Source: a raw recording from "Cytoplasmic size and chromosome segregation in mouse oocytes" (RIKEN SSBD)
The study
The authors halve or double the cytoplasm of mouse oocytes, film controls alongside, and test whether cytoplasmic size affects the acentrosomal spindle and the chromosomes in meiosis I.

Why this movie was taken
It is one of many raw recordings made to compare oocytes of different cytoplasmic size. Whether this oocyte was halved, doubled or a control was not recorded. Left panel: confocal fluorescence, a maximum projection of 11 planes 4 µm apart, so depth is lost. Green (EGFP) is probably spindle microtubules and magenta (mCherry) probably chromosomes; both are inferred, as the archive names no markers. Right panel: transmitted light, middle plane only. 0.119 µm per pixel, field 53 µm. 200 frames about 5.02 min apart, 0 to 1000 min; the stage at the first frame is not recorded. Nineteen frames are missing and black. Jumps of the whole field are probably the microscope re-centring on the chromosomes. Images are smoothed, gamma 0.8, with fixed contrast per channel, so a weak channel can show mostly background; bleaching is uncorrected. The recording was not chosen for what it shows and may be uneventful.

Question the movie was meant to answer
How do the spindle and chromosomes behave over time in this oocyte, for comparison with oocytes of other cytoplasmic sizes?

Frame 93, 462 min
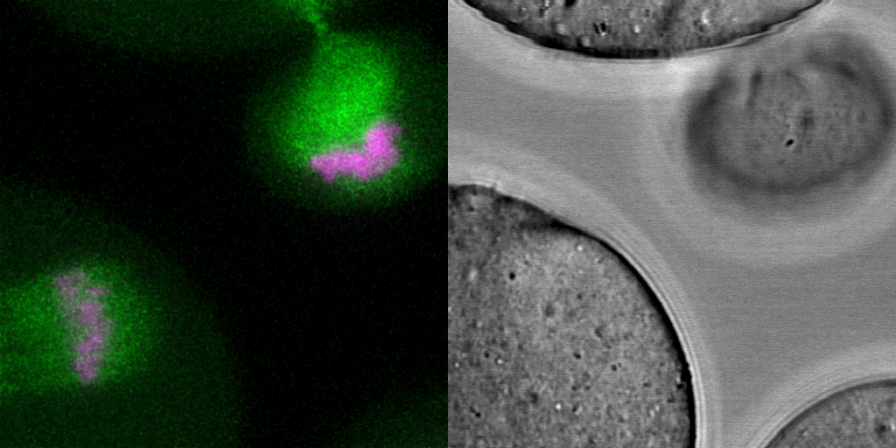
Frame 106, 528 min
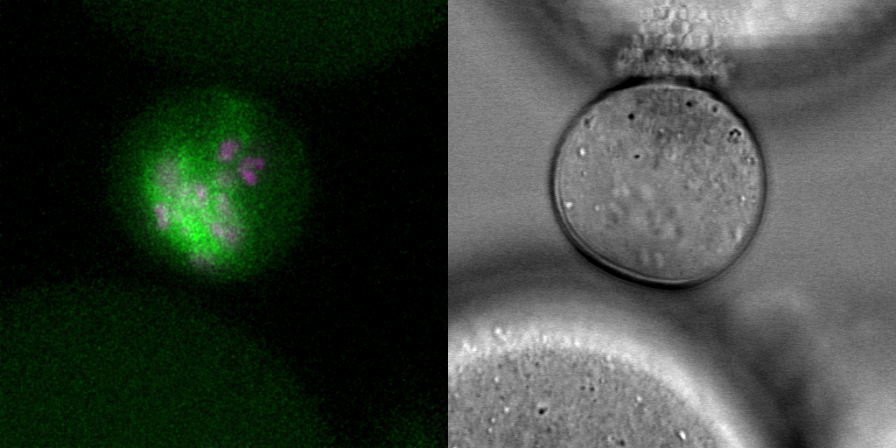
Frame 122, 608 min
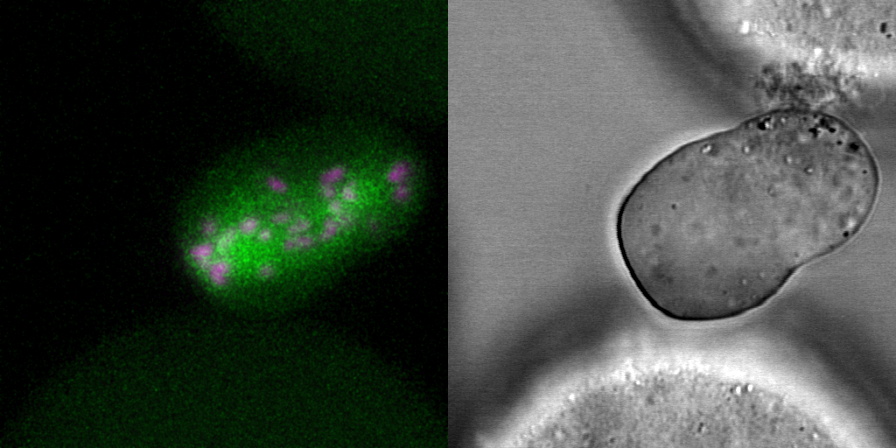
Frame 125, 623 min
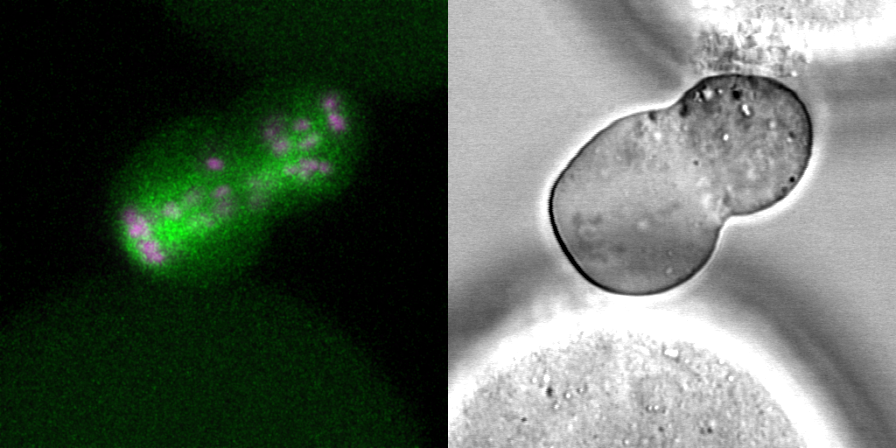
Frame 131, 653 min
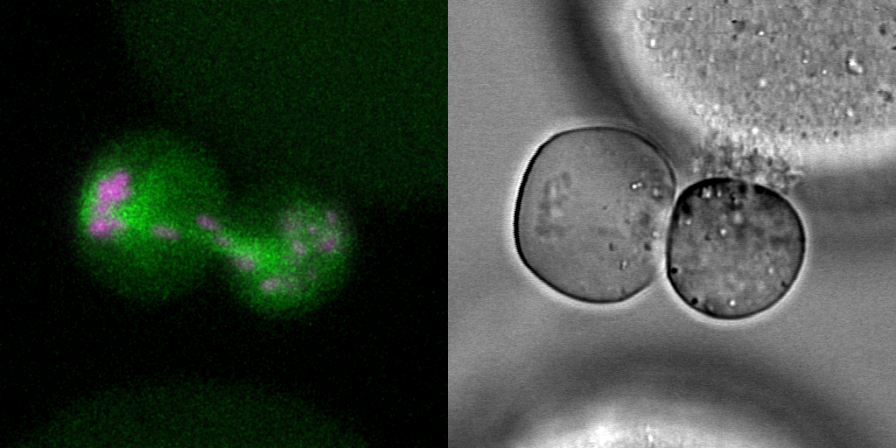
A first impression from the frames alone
The polar body divides and one half leaves M phase although its chromosomes never align. Seen: chromosomes lie scattered through an irregular microtubule array from about 472 min. No plate forms, yet a furrow cleaves the cell (608-653 min), and by 739 min one product has packed its chromosomes and lost its microtubules. Established: unattached chromosomes signal through the spindle checkpoint, and a smaller cytoplasm per chromosome set is generally thought to strengthen that signal. The oocyte itself normally arrests in metaphase II. Inference: a very small cell with misaligned chromosomes should hold longest, but this one divides within about 3 h. It may lack cytostatic factor or checkpoint components, or lose CDK1 activity passively. This bears on the size question because it would separate small volume from checkpoint strength.

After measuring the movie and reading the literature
Polar body cleaves without visible chromosome alignment
In one film of mouse oocytes, a first polar body pinched in two although its chromosomes were never seen lined up; one half lost its microtubules for about two hours while the other kept them, and then the halves seemed to rejoin.

The key tests of mechanism could not be run: this film has no reporter for CDK1, cyclin B, Emi2 or the checkpoint, and depth is lost. What follows is what was seen, in a small sample.

After meiosis I a mouse egg waits in metaphase II, while the fate of its first polar body is seldom filmed. Here the microscope moved onto a neighbour's polar body, identified by the midbody joining it to its oocyte. For some 1.7 h no edge-on plate was seen. Chromosome spread along versus across the array was 0.84-2.95, and minor spread 1.9-3.2 µm against 1.3-1.8 for plates. The ratio alone is imperfect, as it missed two real plates, and an end-on plate could hide at about frames 102-108, just before spread jumps from 3.3 to 5.2 µm. 'Never align' is therefore too strong; 'not seen aligned' is fair.

The array then lengthened over about 75 min and a furrow cut between the chromosome groups, leaving stragglers and a green bridge. Meiosis I anaphase takes two frames in L29. By 734 min the left half had lost 73% of the green round its chromatin while the sister brightened, which excludes bleaching. Compaction was modest and depends on threshold. A smooth outline at the chromatin resembles a nucleus, but no envelope marker exists. From 854 min green flowed back from the contact and the halves seemed to rejoin, so neither the division nor the exit was stable.

Across four movies, 2 of 4 followed polar bodies furrowed without a visible plate: this one and L11's. L11's identity is less sure, its furrow regressed and both sides lost microtubules. Unequal halves occurred in 1 of 4, lasting separation in 0 of 4. Both polar bodies in L35, filmed the same day, did not divide, the earlier one with misaligned chromosomes for 6 h after extrusion. Their follow-up ends near the time at which L11 furrowed, so they may simply be late.

I favour a slow, incomplete exit from M phase in this cell (60%), with degeneration (25%) the main rival and probe drainage through the bridge (10%) open. Sister separation was tested and not shown. The first reader's causes, missing cytostatic factor or checkpoint parts, are untested, and the size argument cannot be assessed.

Division of first polar bodies is already acknowledged (PMC9530936), and sister separation without biorientation has been forced in mouse eggs (PMC8013787). What may be new is the live sequence of unlike halves that rejoin. The source's full text was unavailable.

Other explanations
1) A degenerating polar body pinched by its cortex (about 25%). For: slowness, one half stays M-phase-like, blebbing, incomplete cleavage. Against: furrow across an elongating array, smooth clear outline rather than refractile dense chromatin.

2) A plate hidden by the projection at about frames 102-108, followed by poor segregation (about 15%; compatible with the main explanation). For: near-round chromosome field at 104-108 and the jump at 108-109. Against: in-plane scatter at 100-101 and from 109; chromosomes outside the array at 106.

3) Microtubule probe drained into the sister through the bridge, without a state change (about 10%). For: bridge to about frame 143, sister gains as left loses, and compaction is weak at a high threshold. Against: smooth outline at the chromatin.

4) Bleaching, focus or display scaling (under 3%): the sister brightens in the same frames and the signal later returns.

5) Oocyte fragment (under 3%): midbody.

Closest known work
Nearest: PMC9530936 (opened). It says an egg may have three polar bodies 'if the first polar body divides further'. Same: the event is acknowledged. Differs: human embryos, no chromosomes or spindle filmed. Left as new: a live record of one such cleavage without a visible plate, and unlike halves that later seem to rejoin.

PMC8013787 (opened): mouse MII eggs without microtubules separate about 46% of sister centromeres once CSF and the checkpoint are both disabled. Same: exit without biorientation is possible. Differs: drugs, in the egg.

PMC1794241 (opened): review of CSF and Emi2 arrest in the egg; the passages read do not treat the arrest of polar bodies.

PMC3220673 (opened): one bivalent delays cyclin B1 loss by 2-3 h in bisected oocytes. Differs: meiosis I.

PMC7253481 (opened): my term search found nothing on polar-body behaviour.

PMC5430445, PMC3690527: not opened.

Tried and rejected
Spot intensity for sister separation: undecided, 56 versus 64. Spot counts: 14-29 before and 20-25 after, no rise. Axis ratio alone: rejected as sufficient, as it missed two plates. Total green: unusable after frame 132, when segments merge with the oocyte. Second polar body in the main movie: cut by the frame edge, not scored. An earlier draft argued that L35's holding polar body is smaller (15-18 µm): withdrawn, since the size depends on a brightness threshold and in transmitted light it looks similar.

